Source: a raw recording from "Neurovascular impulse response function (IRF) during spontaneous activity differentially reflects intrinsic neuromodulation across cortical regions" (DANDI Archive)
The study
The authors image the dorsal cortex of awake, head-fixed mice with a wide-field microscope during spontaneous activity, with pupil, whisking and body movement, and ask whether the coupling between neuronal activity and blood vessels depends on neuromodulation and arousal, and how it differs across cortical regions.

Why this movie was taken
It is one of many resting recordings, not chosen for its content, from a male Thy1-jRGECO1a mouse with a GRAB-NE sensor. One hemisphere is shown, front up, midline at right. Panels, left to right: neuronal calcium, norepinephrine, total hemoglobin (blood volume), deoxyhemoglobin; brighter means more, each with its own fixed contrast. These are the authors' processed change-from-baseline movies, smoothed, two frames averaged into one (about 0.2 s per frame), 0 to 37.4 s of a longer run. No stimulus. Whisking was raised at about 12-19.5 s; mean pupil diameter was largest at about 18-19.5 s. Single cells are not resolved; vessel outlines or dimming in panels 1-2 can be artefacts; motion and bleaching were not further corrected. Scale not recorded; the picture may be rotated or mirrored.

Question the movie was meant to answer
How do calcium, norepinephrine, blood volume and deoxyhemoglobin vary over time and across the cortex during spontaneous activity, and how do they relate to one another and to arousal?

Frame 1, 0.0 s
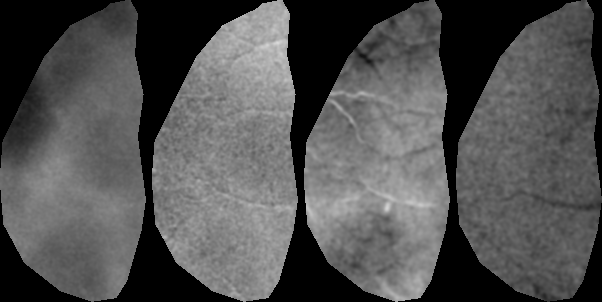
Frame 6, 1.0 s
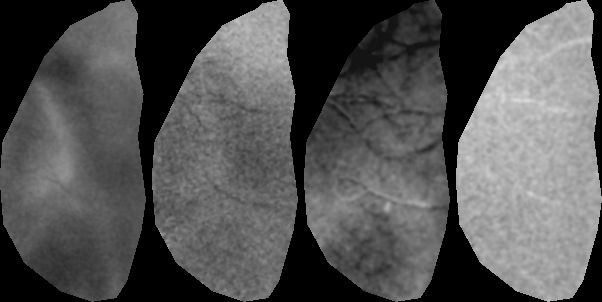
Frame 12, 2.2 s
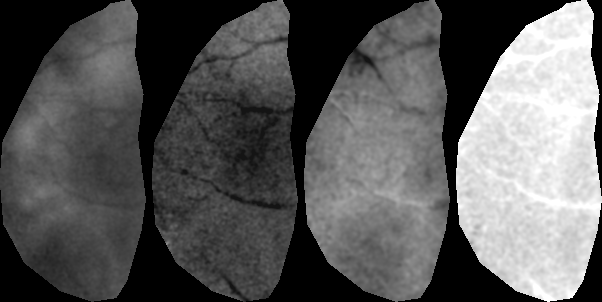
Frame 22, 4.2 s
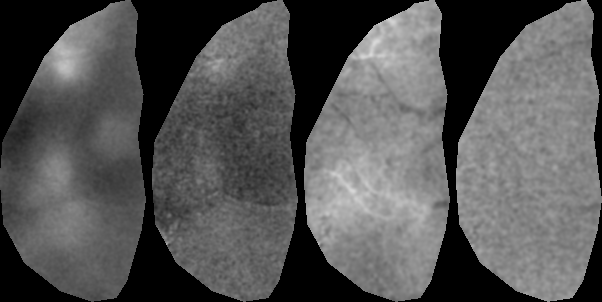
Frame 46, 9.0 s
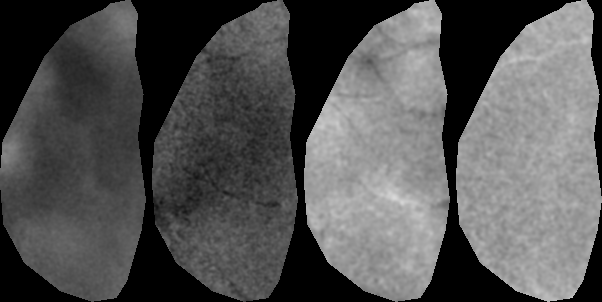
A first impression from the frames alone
The opening seconds and the post-whisking seconds look like the same ordered vascular and neural sequence. Seen: both epochs start with raised lateral branches and posterior vein and a blood-poor posterior patch (0.0 s; 20.2-20.6 s). Frontal vessels then empty into a dark anterolateral cluster (1.0; 21.2 s). Deoxyhemoglobin peaks with bright midline-draining veins and higher frontal norepinephrine (2.0; 21.6 s) and then washes out. The anterolateral calcium site goes from suppressed to active in both (2.0 to 3.2 s; 23.4 to 25.6 s), though later in the second. Background: pupil was large and shrinking at the start. Inference: the movie may open on the tail of an unseen arousal episode, and leaving arousal may follow a stereotyped spatial trajectory rather than generic draining. The notes describe the epochs separately and compare the second with 33-35 s instead.

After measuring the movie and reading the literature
Two calming-down episodes share one brain-wide pattern
In one clip of one resting mouse, the first four seconds and the four seconds after a bout of whisking show matching, same-order changes in blood volume, blood oxygenation and norepinephrine across the cortex, probably because both are the end of an aroused period, but two episodes cannot show a fixed programme.

Not tested first: nothing before 0 s is available, all arousal offsets in the full run could not be aligned, and no cause was manipulated. The count is one pair of epochs in one clip.

The reader's eye was right that the stretches look alike. With frame and pixel averages removed, the four-second sequence from the opening matches the one from 20.2 s better than any other pair in the movie (joint r 0.51). Norepinephrine, blood volume and deoxyhemoglobin each choose 20.0-20.8 s, calcium 22.0 s. Time reversal reduces the match to 0.14, less so for norepinephrine, which is mostly a steady front-high map. In the time box named by the reader, surrogates do as well in 0.8% of cases; the best pair anywhere in such slow signals does as well in 13%.

Could processing or excerpting make this? Clipping, excerpt baseline and hemoglobin leakage into fluorescence were each tested and the match survives (0.44-0.55), though leakage removal cuts norepinephrine from 0.62 to 0.43 and the pair is then no longer the best anywhere; nor is it with two other baselines. Two-frame averaging and light smoothing are short beside these four-second sequences (inference).

The wording needs correcting. Blood volume reaches its trough in the same frame front, middle and back; frontal cortex is already relatively blood-poor from 14 s, and the calcium-site switch occurs 15 times. The opening blood-volume map resembles the whisking-period map (0.71), with norepinephrine and pupil falling, so the clip probably opens on the tail of unseen arousal. Baseline whisking at 0 s and weak calcium and norepinephrine resemblance count against. Fading of one aroused map is not enough: removing it leaves 0.44.

A stereotyped exit is not established. The 35 s event, after a small whisk, shares the hemoglobin pattern but not norepinephrine. Among 101 deoxyhemoglobin-peak-matched pairs this one is first for norepinephrine, sixth jointly, 19th-20th for hemoglobin, so the reader's own refutation test is met for hemoglobin, not norepinephrine. Two episodes resemble each other marginally in 2 of 3 other mice. Frontal constriction does not generalise: frontal blood volume rises with pupil in two mice.

The nearest opened paper, PMC10592480, reports reproducible cortical states and falling pupil after locomotion; undershoot after evoked dilation is known. The source abstract links high-arousal hemodynamics to norepinephrine; its full text was not found. What remains new is one ordered norepinephrine-plus-hemoglobin match, worth testing on every offset in the full runs.

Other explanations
1. Generic rebound after any brief dilation. For: the 35 s event has simultaneous HbT troughs, an HbR peak and similar hemoglobin maps; post-stimulus undershoot is known. Against: no NE match, shallower frontal trough (72 vs 46-50), joint r with that event only 0.27 for the opening and 0.13 for the 20 s epoch (0.39 and 0.35 with another baseline). About 0.6 that it contributes, 0.15 alone.

2. Stereotyped offset trajectory, beyond a fading aroused map plus rebound. For: order-sensitive; survives removal of the aroused map and global signal (0.39, box 0.4%). Against: two episodes, one with unseen onset; Ca 1.6-2 s apart; other mice marginal in 2 of 3. About 0.2.

3. Chance similarity of slow, smooth signals. For: any-pair p 0.13. Against: fixed-box p 0.008, though the box was chosen by the reader from these same frames. About 0.1.

4. Processing or optical artefact. HbT and HbR share channels and NE falls to 0.43 after local hemoglobin removal, so the panels are not four independent confirmations; match survives. As main cause about 0.07.

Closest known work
PMC10592480 (opened as passages), nearest: wide-field jRGECO1a and hemodynamics in awake mice; defines locomotion-offset and initial-rest states with reproducible correlation maps, pupil decreasing after offset, anterolateral frontal fluctuation returning. Differs: 10-s correlation maps, no norepinephrine described in the passages read. Left as new: an ordered frame-by-frame match including norepinephrine and hemoglobin in one pair of epochs.

PMC4922613 (opened): global hemodynamics correlate with pupil, noradrenergic contribution suggested; visual cortex, no offset sequence in the passages read.

PMC12604857 (opened): post-stimulus blood-volume undershoot abolished by type-I nNOS ablation; local, whisker-evoked.

PMC11177117 (opened): similar imaging method; undershoot after air puffs; acetylcholine sensor.

PMC6893036 (opened): locomotion raises blood volume in forelimb/hindlimb cortex, frontal none or slightly less; same direction as the front-low map.

PMC8802326 (opened): whisking and fidgets drive much spontaneous hemodynamics.

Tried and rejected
Splicing: none. Front-first emptying: rejected, same-frame troughs. Calcium-site switch as marker: 15 switches, nonspecific. Best pair anywhere: p 0.13. Calcium-only prediction of the frontal trough fails; Ca+NE underestimates it.

My earlier reading that the match is mostly one static aroused map fading: not upheld, 0.44 remains after removing that map.

Frontal constriction as a general arousal effect: not upheld. Front-minus-mid HbT falls with pupil in 4 of 5 clips (-0.75, -0.74, -0.77, -0.35; -0.11 in the same mouse's other clip), but frontal HbT itself RISES with pupil in 2 of these 4 (+0.56, +0.43), where the middle rises more (+0.68, +0.69); it falls in the other three clips (-0.31, -0.60, -0.44). NE front-minus-mid tracks pupil only 0.17 in this clip, 0.39-0.86 in the other four. Crude image-fraction regions, slow traces.

Same-mouse other clip: single-channel matches reach 0.53-0.54 (HbT, HbR) at inconsistent times, joint only 0.33.

